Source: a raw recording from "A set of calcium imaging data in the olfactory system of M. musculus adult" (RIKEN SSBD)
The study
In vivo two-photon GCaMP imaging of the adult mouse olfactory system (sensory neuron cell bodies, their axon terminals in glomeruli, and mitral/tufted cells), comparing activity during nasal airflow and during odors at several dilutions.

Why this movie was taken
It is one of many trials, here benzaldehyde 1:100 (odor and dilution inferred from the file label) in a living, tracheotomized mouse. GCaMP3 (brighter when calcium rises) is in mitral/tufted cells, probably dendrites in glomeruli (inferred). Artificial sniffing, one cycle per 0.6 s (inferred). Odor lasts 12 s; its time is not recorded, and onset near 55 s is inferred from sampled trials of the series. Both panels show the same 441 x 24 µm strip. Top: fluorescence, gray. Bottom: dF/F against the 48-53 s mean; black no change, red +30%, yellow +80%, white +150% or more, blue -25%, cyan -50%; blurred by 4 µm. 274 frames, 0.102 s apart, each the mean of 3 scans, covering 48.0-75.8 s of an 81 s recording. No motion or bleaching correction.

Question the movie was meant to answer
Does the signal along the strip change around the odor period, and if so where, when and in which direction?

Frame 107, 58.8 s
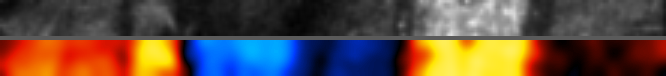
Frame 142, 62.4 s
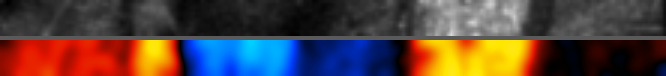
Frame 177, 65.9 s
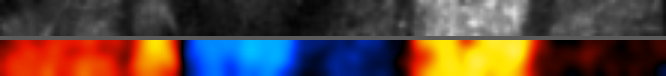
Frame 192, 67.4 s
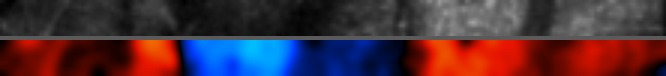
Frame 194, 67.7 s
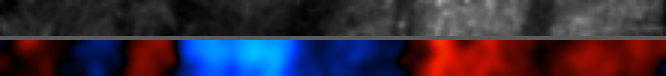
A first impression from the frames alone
A single curved process seems to pulse out of phase with the tufts beside it. Seen: during odor a fine arc-shaped process stands out along this border (for example at 55.9, 56.7, 59.1, 63.9 and 66.2 s); it is hard to see before odor and fades afterward. When the broad domain peaks and the strip's center is low (59.1, 61.4, 63.9, 66.2 s), the largest dF/F in the strip lies along the arc. When the broad domain is in its trough (59.9, 62.4, 65.4, 65.9 s), the strip's center is brightest. Inference: the process may be a dendrite of a cell belonging to a different glomerulus, perhaps the early-responding end domain, or a tufted-cell branch with earlier sniff timing than its neighbours. The notes treat the strip as one unit with one phase.

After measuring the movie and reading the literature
Thin fiber pulses off-beat beside its neighboring domain
During an odor, a thin curved fiber along the edge of a narrow active domain in one imaged field of a mouse olfactory bulb brightens at a different moment of each artificial sniff from that domain (16 of 16 sniffs in each of the two recordings that show it), but which cell it belongs to was not traced.

What cannot be tested comes first: no movie follows the fiber to its soma or tuft, so its parent glomerulus and cell type are unknown, and everything rests on one arc in one field, seen in two trials.

In the olfactory bulb each glomerulus is often treated as one unit with one timing in the sniff. Here a thin arc bordering a narrow active strip seemed to brighten when the strip was dim. The pixels bear this out. During odor the strip's center lags the broad left domain by 225 degrees of the 0.6 s cycle. The lower arc stays within about 5 degrees of the left domain, in 16 of 16 sniffs, about 130 degrees (215 ms) from the strip. Because I first drew the region after seeing the phase map, I chose arc pixels from half the sniffs and tested the other half: 8 of 8 both ways. Trial 15 gives the same, 16 of 16. Trials 12 and 11 do not show the arc; their field or focus appears shifted, so they neither repeat nor refute it.

The offset is not exact antiphase. The upper arc overlaps strip signal and has mixed phase. The peak of dF/F moves between arc and center clearly in trial 14 but only slightly in trial 15.

Could processing create it? Each frame averages three scans, which damps fast swings but treats arc and strip alike, so it cannot create a 215 ms difference. Optical thickness and smoothing blend neighbors, which dilutes the difference. The dF/F display depends on a dim baseline, but phases were taken from gray fluorescence. The 24 µm excerpt hides where the fiber goes. Inner, middle and outer arc share one phase and shift regressors change little, against motion.

The best explanation, inferred at about 55%, is a neurite of a mitral/tufted cell driven by an earlier input than the strip's. Against a simple tie to the left domain: several domains fire early, and the background-subtracted arc rises later and falls more slowly. In trial 14 its phase also matches faint airflow-domain residue. An early sister cell of the strip's own glomerulus remains possible (27%).

A short process nearby also pulses near left phase, but its region pulses in plain air before odor, is weak in trial 12, and shares almost no residual fluctuation with the arc. I do not use it as evidence for the arc's identity.

The likely source paper could not be opened. The nearest opened paper, PMC6597857, reports timing diversity among cells of one glomerulus. What remains is a clean single example of an expected phenomenon, and a caution that whole-domain regions can blend two sniff phases.

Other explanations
1) Early-timed sister cell of the strip's own glomerulus, about 27%. FOR: sister-cell timing diversity is published (PMC5890244, opened); the arc hugs the strip. AGAINST: nothing decisive; only tracing would separate it.
2) Another process type (axon, interneuron, off-target labelling), about 10%. FOR: cell identity is itself inferred. AGAINST: the record gives mitral/tufted GCaMP3.
3) Haze or overlapping signal from left or airflow domains, about 6%. FOR: weak left-phase haze around the arc; short-process region pulses with plain air before odor; airflow residue near the same phase in trial 14. AGAINST for the arc: thin curve, phase unchanged by local subtraction, airflow coefficient about zero, pre-odor pulsing only 0.73. For the short process this rival is materially stronger.
4) Sniff-locked motion of a bright edge, about 2%. AGAINST: inner, middle and outer arc share phase (-12, -5, -1 deg), whereas a moving edge would give opposite flanks; shift regressors do not remove it.
5) Constant arc with only the center swinging: refuted for the lower flank; for the upper arc the center's swing does contribute to the contrast.

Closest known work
Nearest opened: PMC6597857 (passages). Same: artificial inhalation, two-photon imaging, individual cells of one glomerulus differ in inhalation dynamics, and glomerular signal sums mitral and tufted primary dendrites. Differs: somata and whole-glomerulus signals; in the passages read, no single process out of phase with neuropil beside it.
PMC5890244 (passages): sister mitral/tufted cells with diverse sniff-locked timing; spikes in awake mice, no dendrite imaged.
PMC8059884 (passages): glomerulus-specific timing of input onto mitral/tufted dendrites; glutamate sensor.
PMC3610170 (abstract only): sniff-driven population dynamics.
Iwata et al. 2017: not accessible.
Left as new: only the direct, sniff-by-sniff view of one thin process off-phase from the domain it borders.

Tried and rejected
Rejected for the arc: motion, saturation and repeated frames, haze by local subtraction, constant arc, circular ROI choice (held-out sniffs). Not supported: arc and short process as one cell; residual correlation -0.02 (trial 14) and 0.13 (trial 15) after subtraction, 0.14 and 0.21 raw. A check's whole-trace regression gave the arc a large coefficient for the big domain, but its sniff phase is 25 deg earlier than that domain. Checks failed by script error and were replaced by checks. My first submission misordered the trial counts and overstated the background-subtracted trial-15 count; both are corrected here.

